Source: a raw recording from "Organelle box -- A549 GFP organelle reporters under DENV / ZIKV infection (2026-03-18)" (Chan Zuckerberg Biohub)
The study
Live A549 human lung adenocarcinoma cells, each well carrying one GFP-tagged organelle marker, were imaged every 6 h in two uninfected wells, a dengue-infected well and a Zika-infected well. The collection compares organelles and cell appearance across these conditions. Nobody chose this field for what it shows, and it may be uneventful.

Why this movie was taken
It is one of nine fields of the Zika well, D6, with this marker; fields may overlap and are not independent replicates. Left: GFP-tagged RAB11A, a marker for recycling endosomes, as a maximum projection that may not span the cells' whole depth (gamma 0.7, fixed contrast; the brightest parts can saturate). Right: label-free phase of the same field, one plane, reconstructed from brightfield. Spinning-disk confocal, 0.353 µm per pixel. Only 4 frames, at 0, 6, 12 and 18 h after the first; filming began a few hours after virus was added, dose not given. No channel reports which cells are infected. Cells can move, divide or detach unseen between frames. Bleaching, drift and focus are uncorrected.

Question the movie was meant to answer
In a well given Zika virus, do the RAB11A signal and the cells' number, shape or arrangement change over 18 h, and if so, how?

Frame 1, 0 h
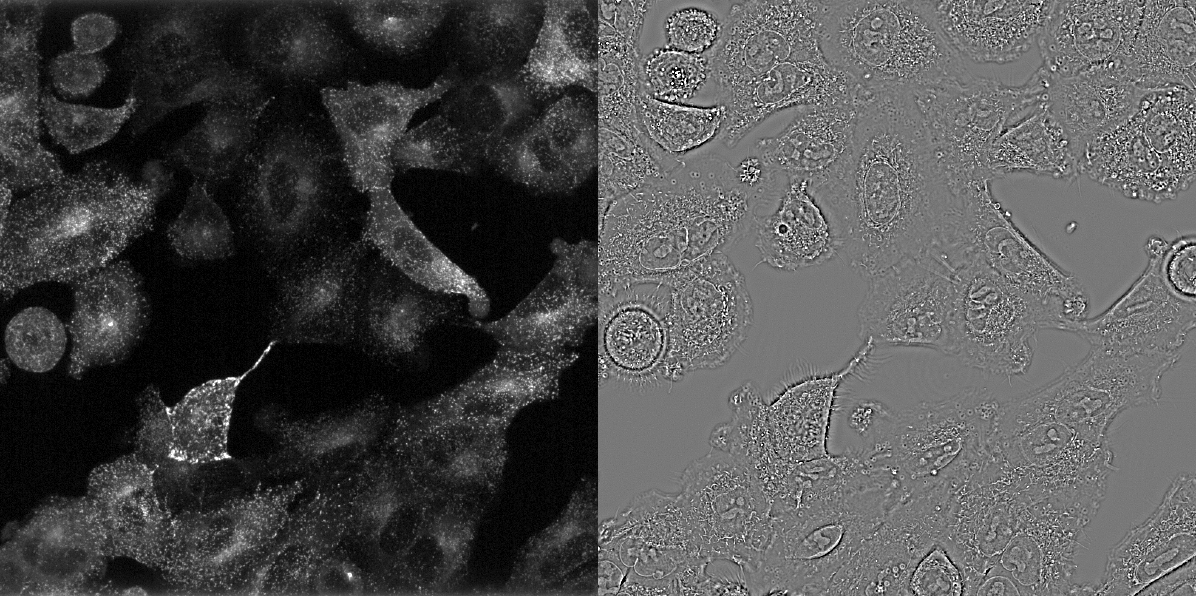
These A549 lung epithelial cells recycle membrane through RAB11A endosomes. Endocytosed receptors and adhesion proteins pass through a recycling compartment, typically near the microtubule-organising centre, and RAB11A with its effectors and motors carries vesicles back to the surface. Zika virus enters by endocytosis, replicates on remodelled ER membranes and leaves through the secretory pathway. Work on other flaviviruses suggests that RAB11 may help in release, so infection could plausibly redistribute this compartment or, later, kill cells.

At this start, a few hours after virus was added, most cells look healthy: flat, well spread and joined in a sheet with open gaps. Their RAB11A sits in many small puncta out to the cell margins, and in many cells is densest in one patch beside the nucleus, the expected recycling layout. Brightness differs several-fold between neighbours, probably through unequal expression of the tagged protein or cell thickness. One contracted cell concentrates signal along its edges and a thin process, perhaps because its membrane is folded or it is retracting. A round cell with radiating fibres and diffuse signal is probably in mitosis, although rounding before detachment is possible. None of this identifies infected cells; the frame serves as the baseline.

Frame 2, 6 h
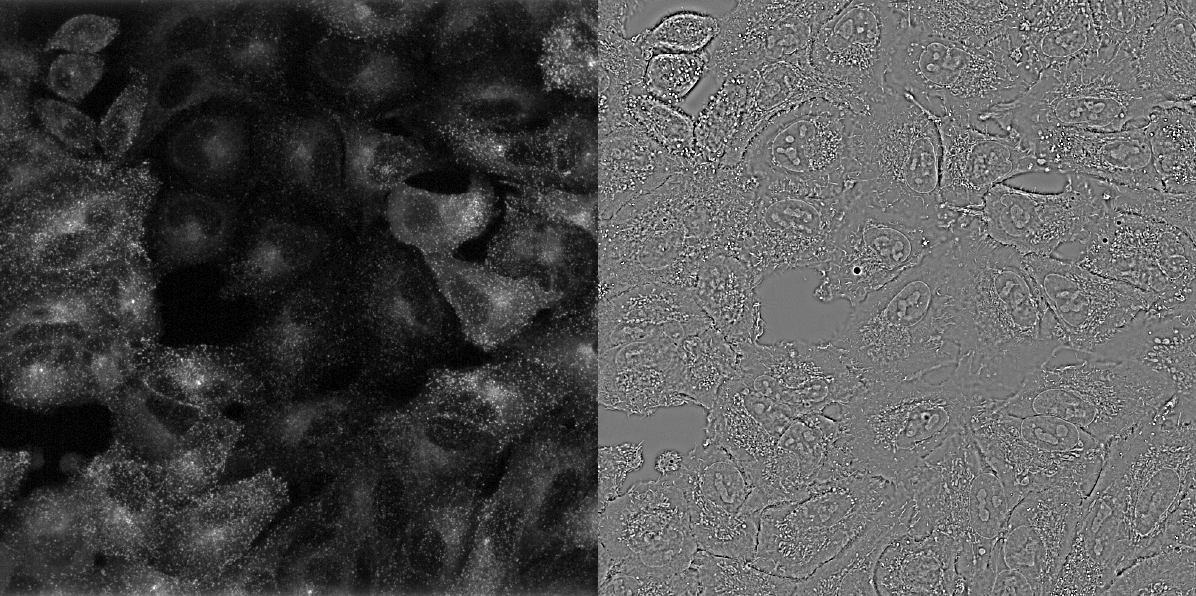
The A549 cells spread and crowd together into a nearly continuous sheet, with no visible sign of virus-induced damage. Flat cells now occupy most of the open ground, including the large gap beside the bright pair, leaving only a few small gaps. Migration and spreading, probably helped by division, can account for this; cells entering from outside the field may add to it. The large round cells are gone and no widespread rounding has replaced them, which fits completed mitosis and respreading, although division went unseen and detachment remains possible.

RAB11A keeps its recycling layout: scattered puncta plus a patch beside many nuclei. Two bright neighbours, probably the same pair as before, have changed shape and position; one holds its puncta mainly on one side of the nucleus, as a migrating, polarised cell could. The contracted, bright-edged cell is no longer recognisable, so it may have respread, moved or detached. Infection could still be present without altering these features.

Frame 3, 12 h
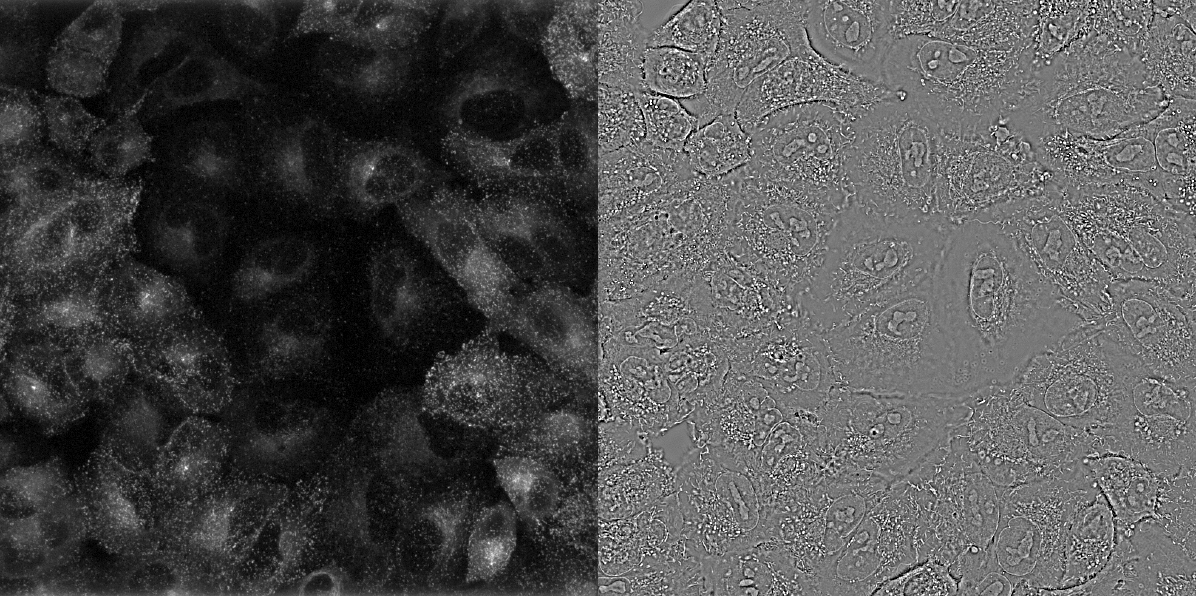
The A549 cells finish closing their sheet and keep rearranging within it, still without clear virus-induced damage. Neighbours have spread over the open ground left at 6 h, leaving only small gaps, and visible nuclei number about 54 against about 40 at the start, so the field has gained cells by division, immigration or both. Several central cells are now very flat: their granular organelles cluster around the nucleus, while a broad, smooth lamella extends outward. Active spreading explains this most simply. Infection can also gather organelles near the nucleus, but these cells show nothing that separates the two.

Most cells keep punctate RAB11A with patches beside many nuclei, but individual cells reorganise it. A large, apparently binucleate cell had a compact patch beside its nuclei at 0 and 6 h; the patch is now drawn out into strands along them, and a few dark vesicles lie close by. The bright pair, if tracked correctly, has elongated. Another cell, probably the punctate one seen at 6 h, is more compact, with dense puncta reaching its ragged margin and lying over its smooth, oval nucleus in projection. Retraction or thickening could concentrate them without more recycling. These are changes in single cells, not a field-wide shift, and no widespread rounding, vacuolation or cell loss accompanies them.

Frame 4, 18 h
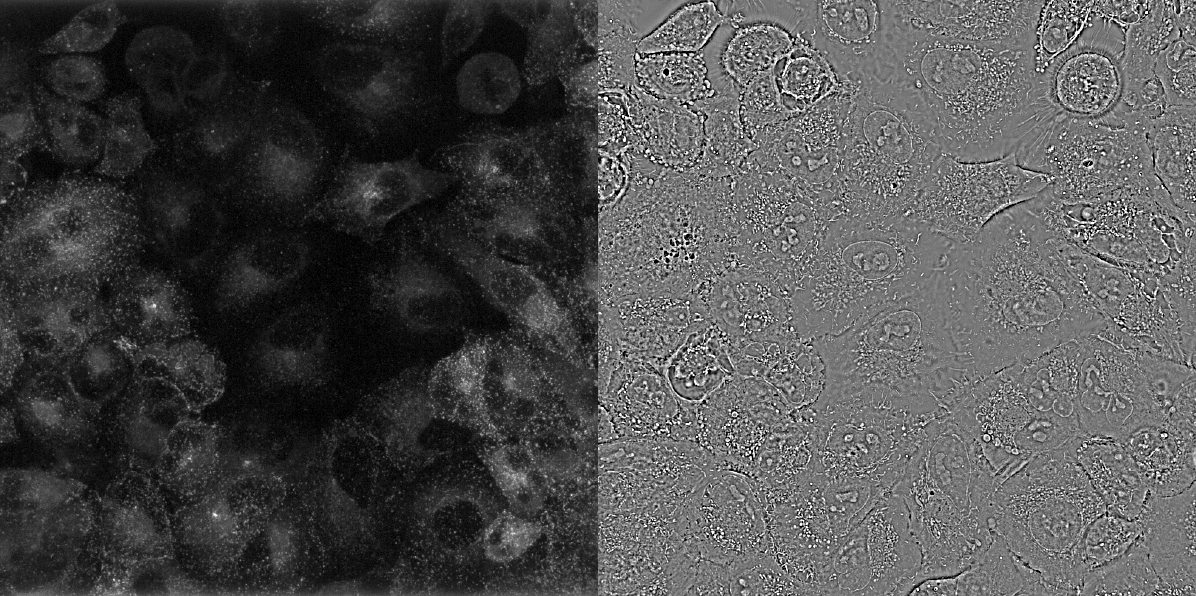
The A549 sheet stays nearly continuous, but a few cells that were flat at 12 h now round up or shrink. One round cell with diffuse RAB11A and fine fibres to its surroundings has risen where a flat cell lay, probably for mitosis, when endosomes commonly disperse. A second, dim one could be dividing or losing adhesion. Beside it, and again elsewhere, a rough-textured cell stands in a smooth-walled space with crescent-shaped clefts. The second of these keeps only a diffuse central RAB11A haze; the puncta outlining it probably belong to neighbours. They could be dying cells or cells engulfed by neighbours, as in entosis of epithelial cancers (PMC10907354). In another laboratory's Zika-infected A549 cultures, rounding began to lower layer impedance at about 24 h (PMC9431523), so early infection damage is possible; isolated examples occur without infection.

The large binucleate cell now holds many dark vesicles of about 1 µm where there were a few at 12 h, and its RAB11A patch has become a diffuse zone around them without visibly coating them. Where the compact punctate cell had a smooth, oval nucleus, two adjoining cells now have deeply lobed nuclei, each with a granular mass and RAB11A patch in its hollow. Zika gathers ER beside the nucleus (PMC10754076) and might indent it, but uninfected wells also contain lobed nuclei. One central cell's granules spread farther from its nucleus, favouring reversible shape change there. Most other cells keep puncta and juxtanuclear patches, though dimmer than at 0 h. No field-wide RAB11A redistribution or major cell loss is evident.

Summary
A549 cells return endocytosed membrane and receptors to their surface through RAB11A endosomes, typically gathered near the microtubule-organising centre and dispersed as vesicles toward the margin. At 0 h, well-spread cells in a sheet with large gaps show this layout: scattered puncta, often with a patch beside the nucleus. By 6 h, cells have spread and crowded over most open ground; by 12 h, the sheet is almost closed, with very flat central cells extending smooth lamellae around perinuclear granules. Migration, spreading and added cells, by division or immigration, explain this. RAB11A changes locally: one compact cell is densely punctate at 12 h, and one large, apparently binucleate cell loses its compact patch, which forms strands at 12 h and a diffuse zone around accumulating dark vesicles at 18 h. By 18 h, several formerly flat cells have rounded or shrunk, one probably in mitosis and two in crescent-edged spaces, and two adjoining cells have deeply lobed nuclei. The sheet otherwise persists, and most cells retain the recycling layout.

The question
The movie answers partly. Cell arrangement clearly changes: open ground falls from at least 11% at 0 h to about 1% at 6 h and almost none afterwards, and visible nuclei rise from about 40 to about 54 by 12 h, although immigration cannot be separated from division. Three uninfected fields also close, from 9–38% open ground to under 3%, so closure needs no virus. Shapes change individually, with a few rounded or shrunken cells at 18 h. RAB11A shows no consistent field-wide redistribution. Its mean signal over covered ground falls by about a quarter, against 2–15% in three uninfected and two other Zika fields; shared bleaching alone is therefore unlikely, and thinning or a changed mix of bright and dim cells may add to it. This is one field, and the other Zika fields do not share the size of the drop. None of these changes can be attributed to Zika, because infected cells are not identified. In another study, Zika-infected A549 layers began losing impedance through cell rounding at about 24 h (PMC9431523), so absence of widespread damage does not show absence of infection.

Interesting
First, the round cells with radiating fibres at 0 and 18 h have diffuse RAB11A without an obvious juxtanuclear patch. Mitotic dispersal of recycling endosomes is likely, but the chromosomes are not labelled. A DNA dye and imaging every few minutes would test it.

Second, the binucleate cell gains dark vesicles between 12 and 18 h as its RAB11A patch loosens, but RAB11A is no brighter over them than around them. This gives no support to swollen recycling endosomes; virus-induced vacuoles and lipid droplets remain possible, with low confidence. Cells packed with similar vesicles occur in an uninfected well. Lipid and lysosome dyes and viral envelope staining could distinguish them.

Third, two rough cells at 18 h sit inside smooth-walled spaces with crescent clefts; in the clearer one, RAB11A is a diffuse central haze, unlike the contracted cell at 0 h, whose edges it outlines. Engulfment by a neighbour, as in entosis (PMC10907354), or shrinkage during death could produce this. A membrane dye with z-stacks and a death marker would separate them.

